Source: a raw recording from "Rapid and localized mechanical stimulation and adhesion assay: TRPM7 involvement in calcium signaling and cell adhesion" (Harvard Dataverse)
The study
The authors vibrate the soft gel beside single human umbilical vein endothelial cells (HUVECs) with a glass probe and record intracellular calcium. One series varies gel coating; the other compares siRNA against the ion channel TRPM7 with non-targeting siRNA.

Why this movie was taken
One of many single-field recordings made to compare conditions, not chosen for what it shows. This is a non-targeting siRNA control (electroporated 2 days earlier) on fibronectin-coated 20 kPa polyacrylamide at 37 C. Left: DIC. Right: same field, YPet/ECFP ratio of the Cameleon sensor (higher = more calcium): blue <=1.5, cyan 2.0, green 2.7, yellow 3.7, red >=5 (log scale). Brightness follows sensor fluorescence; colour in dim areas is unreliable. 40x widefield, about 0.4 µm per pixel (inferred). 24 unevenly spaced frames over 622 s: frames 1-7 every 30 s (0-180 s), a pause, frames 8-16 every 6-7 s (329-382 s), then every 30 s. The stimulus (about 207 Hz, probe nominally 6 µm from the cell edge, then lifted) fell in the unfilmed pause between frames 7 and 8; probe position is not logged. Fluorescence smoothed and background-subtracted; no bleach or drift correction.

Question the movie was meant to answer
Does the calcium ratio differ before and after the vibration and, if so, where in the cell and for how long?

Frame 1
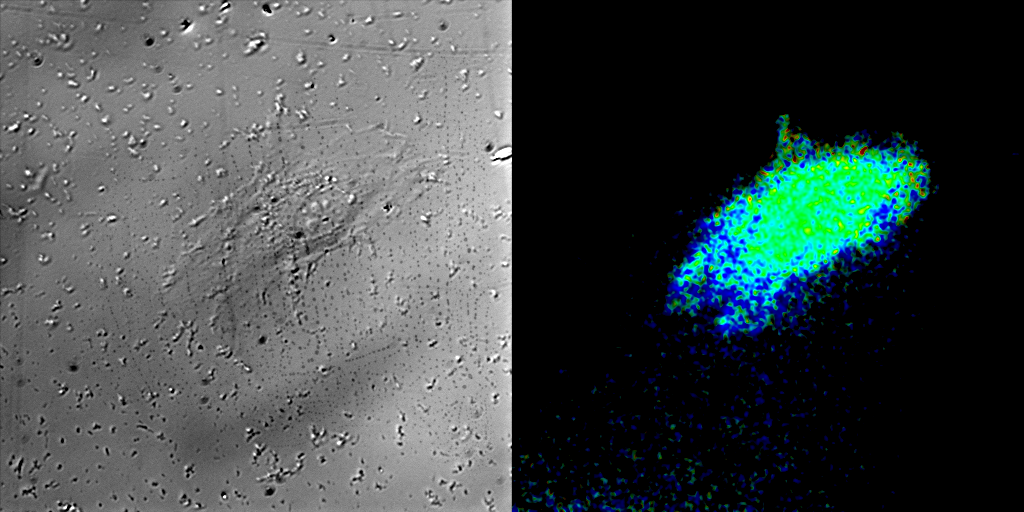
A single endothelial cell, spread on fibronectin through integrin adhesions, is at rest and holding its cytosolic calcium low and steady before any stimulus. Endothelial cells generally keep free calcium near 100 nM by pumping it out across the plasma membrane and into the ER. Opening of membrane channels or ER release channels can therefore raise it within seconds. Cameleon reports this because calcium-bound calmodulin wraps its partner peptide and draws ECFP and YPet together, raising the ratio. The vibration will reach the cell through the gel, probably straining its adhesions, actin and membrane. Non-targeting siRNA should leave TRPM7, one candidate mechanosensitive entry route, in place.

In DIC the cell is flat and thin-edged, with a granular, organelle-rich centre around the probable nucleus, as expected of a well-attached cell. The thick cell body sits at a ratio of roughly 2.0-2.7, with no coherent hot spot or wave. The lower ratios toward one end and the scattered high specks at the margin lie where the cell is thin and the sensor dim, so they are weak evidence for real calcium gradients or microdomains. One frame cannot show whether this baseline is stable or the cell oscillates spontaneously; the next six frames test that.

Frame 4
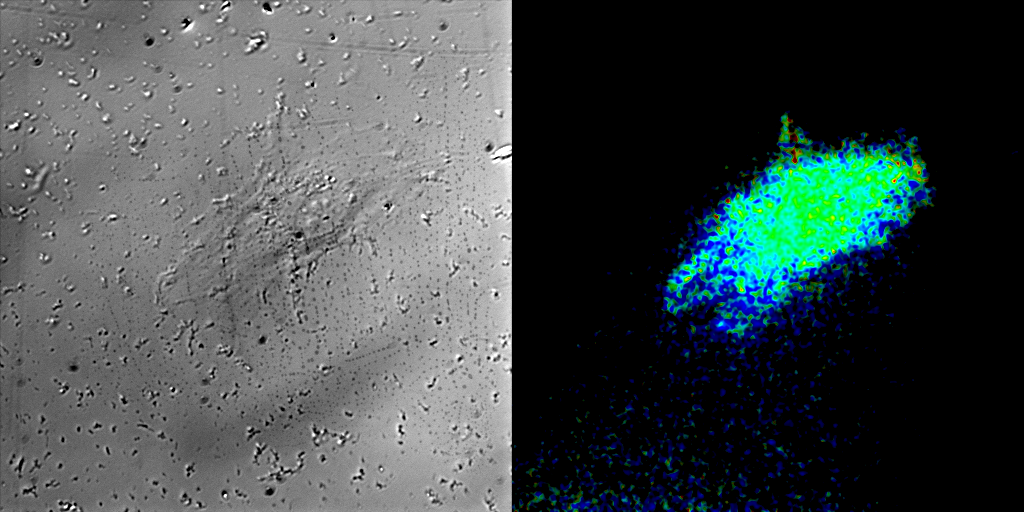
The cell is holding its resting calcium steady, so leak into the cytosol and removal by plasma-membrane and ER pumps appear balanced. By the acquisition schedule these four samples are 30 s apart and span 0 to 90 s. The Cameleon ratio in the thick cell body stays near 2.2-2.3 and that of the thin tapered end near 1.7-1.8, each varying by only a few per cent. The fine speckle reshuffles without forming a patch that grows, spreads or persists. High specks in the dim projection and at the margin come and go the same way, so they are still not evidence for local calcium entry.

The thin tapered end is remodelling while calcium stays flat. In DIC, a straight ridge appears across it at 30 s, is strongest at 60 s and is fading by 90 s, when a curved ridge sharpens along its outermost edge. This is probably actin-driven ruffling or folding of the lamella, and the ratio there shows no matching rise.

So far this argues against slow, whole-cell spontaneous oscillations. A spike lasting only a few seconds could fall between samples, and an oscillation with a period of several minutes is not yet excluded.

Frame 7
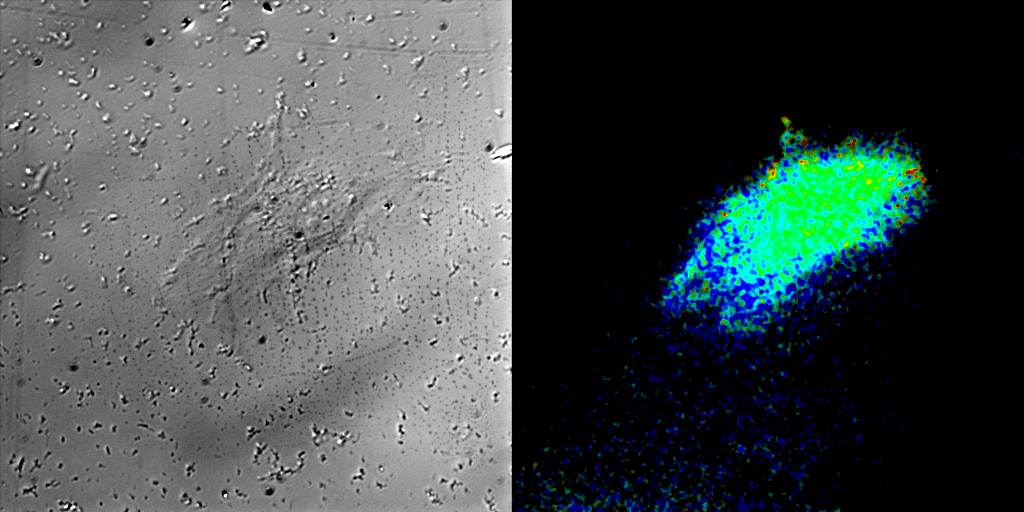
The cell is still holding its cytosolic calcium at rest through the whole 180 s baseline, so leak and pumping remain balanced. By the acquisition schedule these frames cover 90 to 180 s. The Cameleon ratio in the thick body stays near 2.1-2.35; it dips by about 3% at 120 s and recovers by 150 s, which is the size of the baseline flicker. High specks along the thin margins at 150 and 180 s change position and never spread inward, so sensor-poor cytoplasm explains them better than channel opening.

The edges move without a calcium signal. The slender sensor-filled process on the margin beside the nucleus shortens by about 6 µm between 120 and 150 s, like a retracting protrusion or retraction fibre. At the tapered end the curved edge ridge is fading by 120 s and nearly gone at 180 s, fitting a transient ruffle whose actin disassembled or folded back. No coherent ratio rise accompanies either event, so this unstimulated edge movement apparently does not trigger a detectable cell-wide signal. Brief or submembrane signals could still be missed.

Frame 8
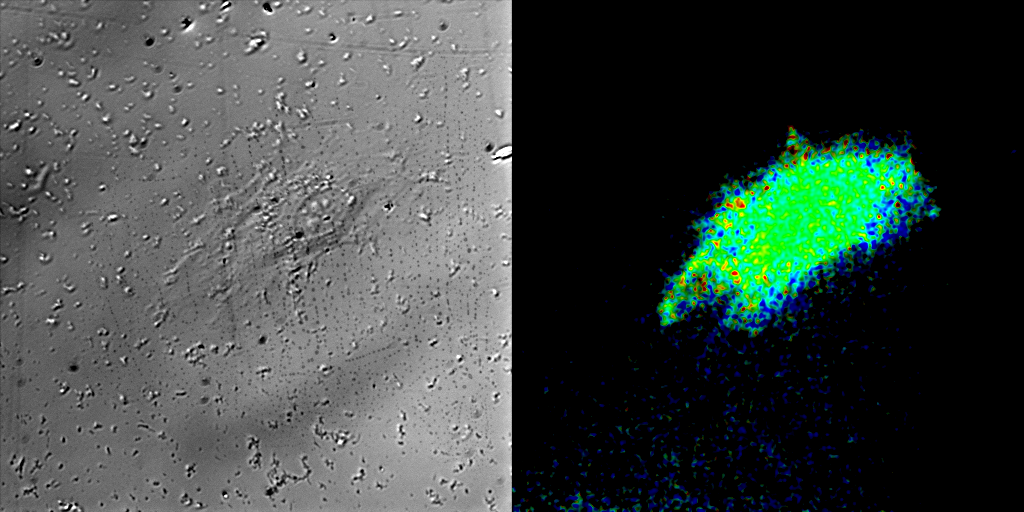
The cell has been vibrated during the pause, and calcium is now raised in a gradient that is steepest at the tapered end. By the acquisition schedule this is about 329 s. The Cameleon ratio is up about 30% in the tapered third, about 13% in the middle third, and about 4% in the opposite third, which is within baseline scatter. The thinnest fifth goes from 1.7 to 2.3, more than twenty times the baseline scatter. Both flanks of the tapered third rise together and the far end does not fall, so misregistration of ECFP and YPet, which would raise one edge and lower the other, is unlikely; DIC focus is unchanged.

This probably reflects local calcium entry at the strained end with limited spread. In HUVECs on similar gels, such responses need extracellular calcium, and blocking stretch-activated channels, emptying the ER or inhibiting PLC leaves mostly local rises near the probe [PMC3203865]. The distribution here resembles that local class, though an earlier, larger or wider peak may have gone unfilmed, and nothing identifies TRPM7.

Particles on the gel just beyond the tapered end were displaced during the pause, so the probe probably landed there. The tip now ends in a new sensor-filled lobed knob about 4 µm beyond its former edge, perhaps blebbing or membrane dragged by the strain. At the opposite end the margin lies slightly further in, with a small sensor-filled speck outside it. The cell stays attached.

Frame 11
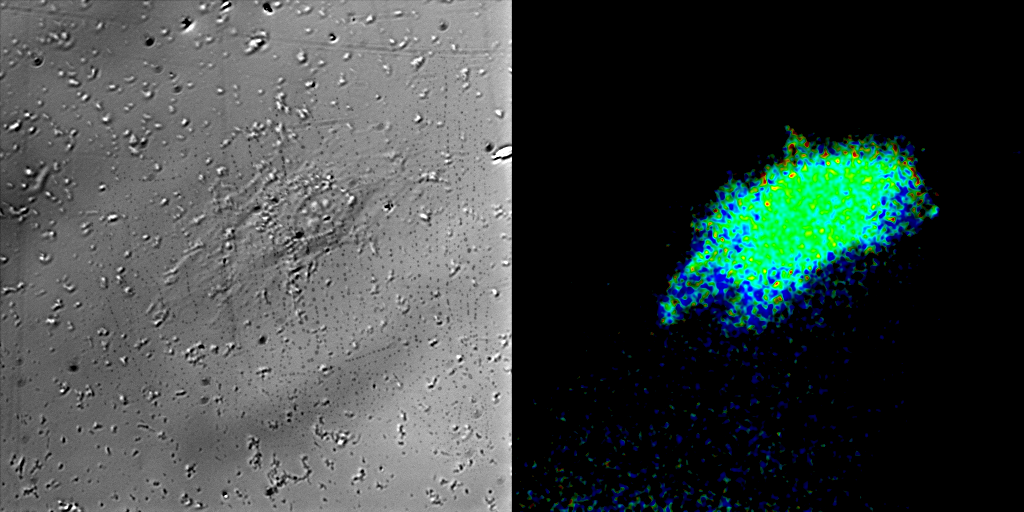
The cell is clearing the calcium from its tapered end within seconds, so entry or release there had probably already stopped. By the acquisition schedule these four frames span 329 to 349 s. In the thinnest fifth of the cell the Cameleon ratio falls from 2.3 to 2.0 in the first 7 s and to about 1.85 by 343 s: half of the visible rise is gone in 7 s and three-quarters in 14 s, roughly a 6 s time constant. The decline then levels off about 7% above baseline rather than reaching it.

The perinuclear body is slower. It stays about 8% above baseline at 336 s while the tip drops, so the highest ratio passes from the tapered side to the body. Thin cytoplasm, with much pump-bearing membrane per volume, should empty fastest, and some calcium probably diffuses into the thicker body. No regenerative front travels inward, and the opposite end barely changes. Cells can respond more widely when IP3 releases ER calcium [PMC3203865]; no such amplification is seen here, although it could have come and gone during the pause.

In DIC the new lobed knob at the tapered tip persists and the cell remains spread, so detachment does not explain the drop.

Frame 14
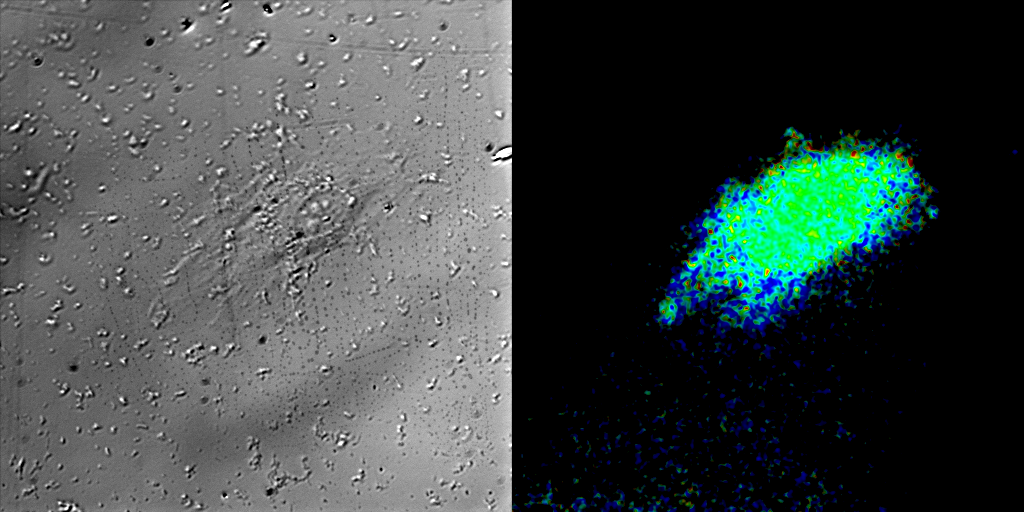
The cell has finished the fast part of its recovery and holds calcium slightly above rest, with no second rise. By the acquisition schedule these frames cover about 349 to 368 s, still in the rapid series. The Cameleon ratio in the tapered third stays about 7-8% above its pre-stimulus level, while the middle third drifts from about 6% to 4% above and the opposite third is within baseline scatter. The small residue could be slow pumping, calcium unloading from stores and buffers, or a persistent small leak through strained membrane. A change in the sensor itself is also possible, since bleaching is uncorrected. Isolated high specks do not grow or spread, so they do not indicate repeated channel opening or ER release.

With 6-7 s sampling, a whole-cell oscillation or slow wave should have been caught, so the fast rise appears to be a single event.

In DIC the lobed knob at the tapered tip becomes more prominent, while the cytoplasm joining it to the body stays narrower than before the vibration. The tip is therefore probably still blebbing or ruffling after calcium has mostly recovered, and the rest of the cell remains spread and attached.

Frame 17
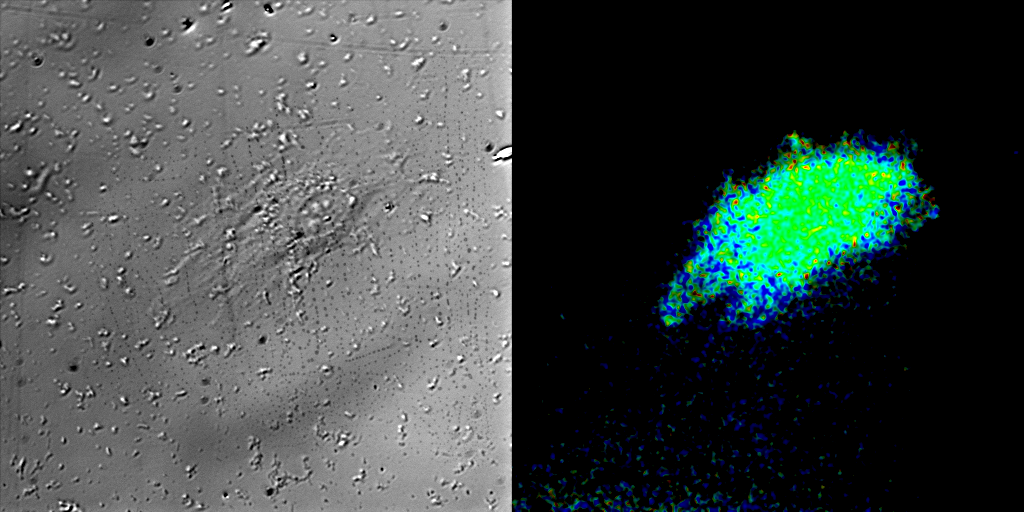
The cell's calcium is still settling on the tapered side, with a small residue over rest and no new wave. By the acquisition schedule these frames run from about 368 to 412 s, covering the last rapid samples and the first after a 30 s gap. In the tapered third the Cameleon ratio sits about 8% above baseline, falls to 5% by 382 s, then reads 9% at 412 s. The whole cell steps up by about 4% in that last frame, alike in all regions and no larger than the baseline's own range. A uniform step that coincides with slower sampling could be reversible sensor darkening during the rapid series as easily as calcium, and it sends no front inward. A brief spike could now fall between samples.

The edges are changing shape. In DIC the lobed knob at the tapered tip is prominent to 382 s and softens by 412 s, as blebs or a ruffle would when they retract. On the margin beside the nucleus, the remnant of the slender process begins to withdraw, gathering into a dense blob that moves toward the cell by 412 s. These movements accompany no local ratio rise, so they look like slow cytoskeletal remodelling rather than a calcium response.

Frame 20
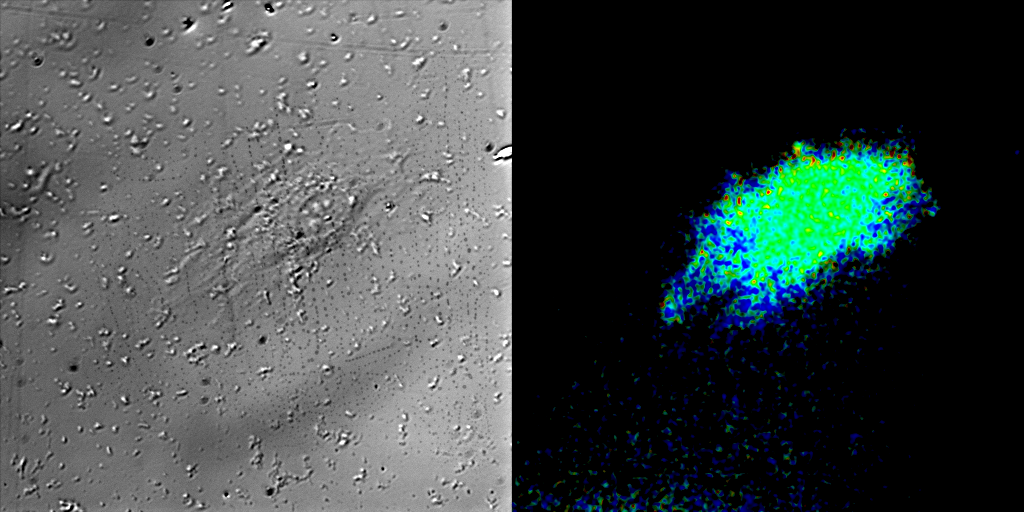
The cell completes its recovery, and no delayed or sustained entry follows the vibration. By the acquisition schedule these frames cover about 412 to 502 s, reaching nearly three minutes after filming resumed. In the tapered third the Cameleon ratio falls from about 9% above its pre-stimulus level to 6-7% at 442-472 s and about 2% at 502 s, close to the baseline scatter. The middle and opposite thirds end within 2-3% of baseline. A slow tail of this kind fits continued pumping and unloading of stores or buffers after the fast clearance, though an uncorrected sensor drift of a few per cent cannot be excluded. High specks along the margins reshuffle without spreading inward, so they do not indicate entry along one edge. At 30 s sampling, brief spikes could still be missed.

The slender process on the margin beside the nucleus keeps retracting: its tip withdraws about 3 µm in these 90 s, carrying its dense blob toward the cell body, as when a protrusion or retraction fibre loses its adhesion and is reeled in. The tapered knob flattens but stays in place, joined to the body by a narrow neck, so its adhesion probably holds. No ratio change accompanies either.

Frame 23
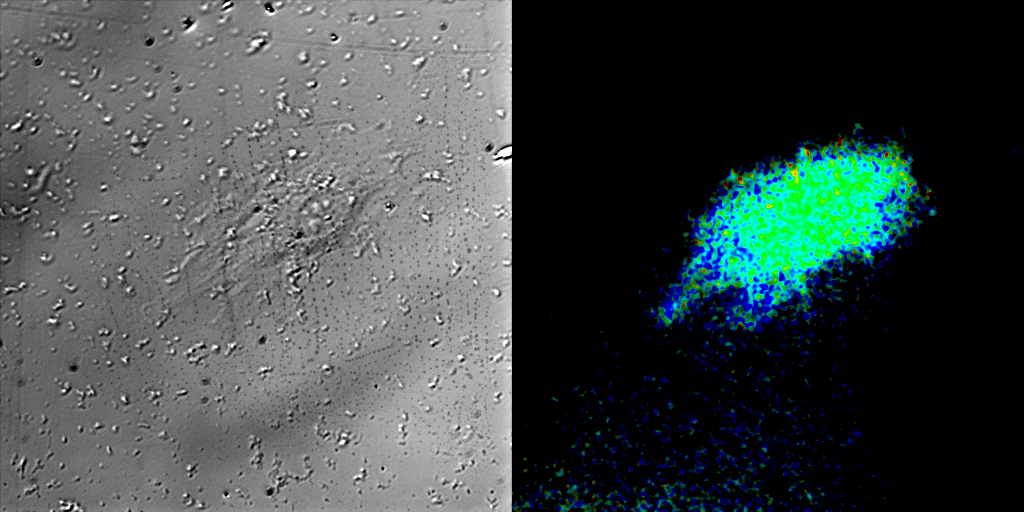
The cell now holds its cytosolic calcium near rest, with no late entry or store release. By the acquisition schedule these frames cover about 502 to 592 s, more than four minutes after filming resumed. The Cameleon ratio stays within about 3% of its pre-stimulus level in the middle and opposite thirds, and about 2-5% above it in the tapered third, too small to separate from sensor drift. A single high spot in the body at 562 s is gone at 592 s and never spreads, so it is not convincing release. Leak and pumping are therefore back in balance, and the vibration leaves no detectable lasting change in calcium handling.

The process on the margin beside the nucleus is drawn in almost to the cell edge, and its dense blob arrives close to the body. The sensor-filled knob at the tapered tip keeps its position at the end of a narrow neck, while the opposite end lies a few micrometres inside its original margin. Thin cytoplasm is probably being slowly withdrawn around adhesions that hold. The process had already begun shortening before the stimulus, so that retraction need not be a response to vibration. The rest of the cell remains spread and attached.

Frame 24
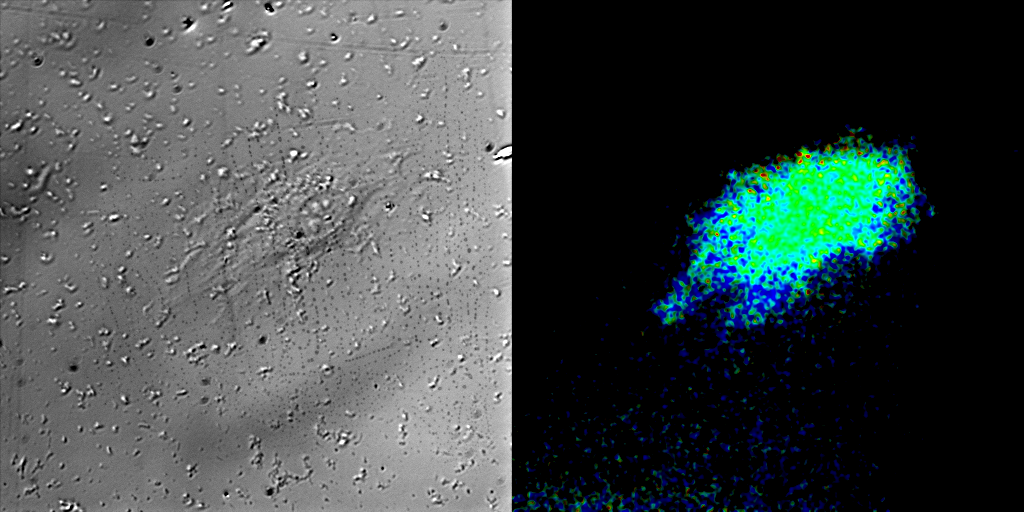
The cell ends the recording with cytosolic calcium at rest, about five minutes after filming resumed. The Cameleon ratio is within about 3% of the pre-stimulus level in every third of the cell: near 2.3 in the perinuclear body and about 1.8 in the tapered end, so leak and pumping are again balanced. High specks at the margins reshuffle without spreading inward.

The cell remains attached but its thin edges have withdrawn. The slender process beside the nucleus is gone from the sensor image, leaving its dense blob near the margin. A sensor-filled knob holds the tapered tip at the end of a narrowed neck, and the opposite end lies about 5 µm inside its first position.

Overall, the vibrated cell showed one post-stimulus rise, strongest toward the tapered end at about 329 s, half gone within 7 s and followed by a small tail that faded by about 500 s. Particles displaced beside that end suggest the probe stood there, so entry at the strained end is the likeliest cause. The vibration left no lasting calcium rise, oscillation or loss of adhesion. A larger response during the pause, and any part played by TRPM7, cannot be judged from this cell alone.

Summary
This spread endothelial cell holds cytosolic calcium low by balancing leak against pumping across the plasma membrane and into the ER. Vibration transmitted through gel, fibronectin and integrins can open membrane channels, and in HUVECs generally the entry can then be amplified by PLC and ER release [PMC3203865]. During the 0-180 s baseline the Cameleon ratio varied by only a few per cent, while ruffle-like ridges crossed the tapered end and a slender process shortened, neither with a calcium change. The stimulus was not filmed, but particles beside the tapered end were displaced during the pause, so the probe probably stood there. At 329 s the ratio was up about 30% in the tapered third, 13% in the middle and 4% (within scatter) in the opposite third. Half of the rise in the thinnest cytoplasm was gone in 7 s and three-quarters in 14 s; a tail of 5-9% on the tapered side faded by about 500 s. The cell stayed attached, with a new knob at the tapered tip and slow withdrawal of thin edges. Label times are inaccurate, so these times follow the acquisition schedule.

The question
Yes, the ratio differs before and after vibration, transiently and locally. The rise is greatest at the tapered end, smaller in the perinuclear body and not detectable at the far end. It decays with a time constant of about 6 s to a small residue, and returns to within a few per cent of baseline by about 500 s. Both flanks of the tapered end rise together and the far end does not fall, so ECFP-YPet misregistration is an unlikely cause, and focus did not change. The pattern in frame 8 resembles the local class of response described for HUVECs on similar gels, where blocking ER release or stretch-activated channels leaves mostly local rises [PMC3203865]. The onset and any larger or wider peak fell in the pause, so the true amplitude and duration are unknown. One control cell says nothing about TRPM7's role; a TRPM7-siRNA cell from the same archive also shows a transient rise after its stimulus.

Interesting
1. The slender sensor-filled process on the margin beside the nucleus shortens by about 6 µm between 120 and 150 s, before vibration, then holds until about 380 s and is drawn in by a further 7 µm by 622 s, carrying a dense blob toward the cell. It is probably a protrusion or retraction fibre being reeled in (good confidence in the retraction, moderate in its identity). A membrane marker with an actin reporter, plus unstimulated cells, would test whether vibration matters.

2. The tapered end carries a new lobed, sensor-filled knob about 4 µm beyond its former edge in the first post-stimulus frame (329 s), on a neck that narrows further by 622 s. Strain may have caused blebbing or dragged membrane outward while thin cytoplasm withdrew around a persistent adhesion (high confidence that it appeared during the pause, low in mechanism). Paxillin and membrane imaging with traction-force microscopy, filmed through the vibration, would test this.

3. The tapered cytoplasm clears within seconds while the perinuclear body stays raised longer. Faster pumping per volume in thin cytoplasm, with diffusion into the body, could explain it (moderate confidence). Pump inhibition, and in-cell calibration with ionomycin and EGTA, would test it. The steady difference in ratio between body and tip is weaker evidence, since sensor thickness and background subtraction could produce it.

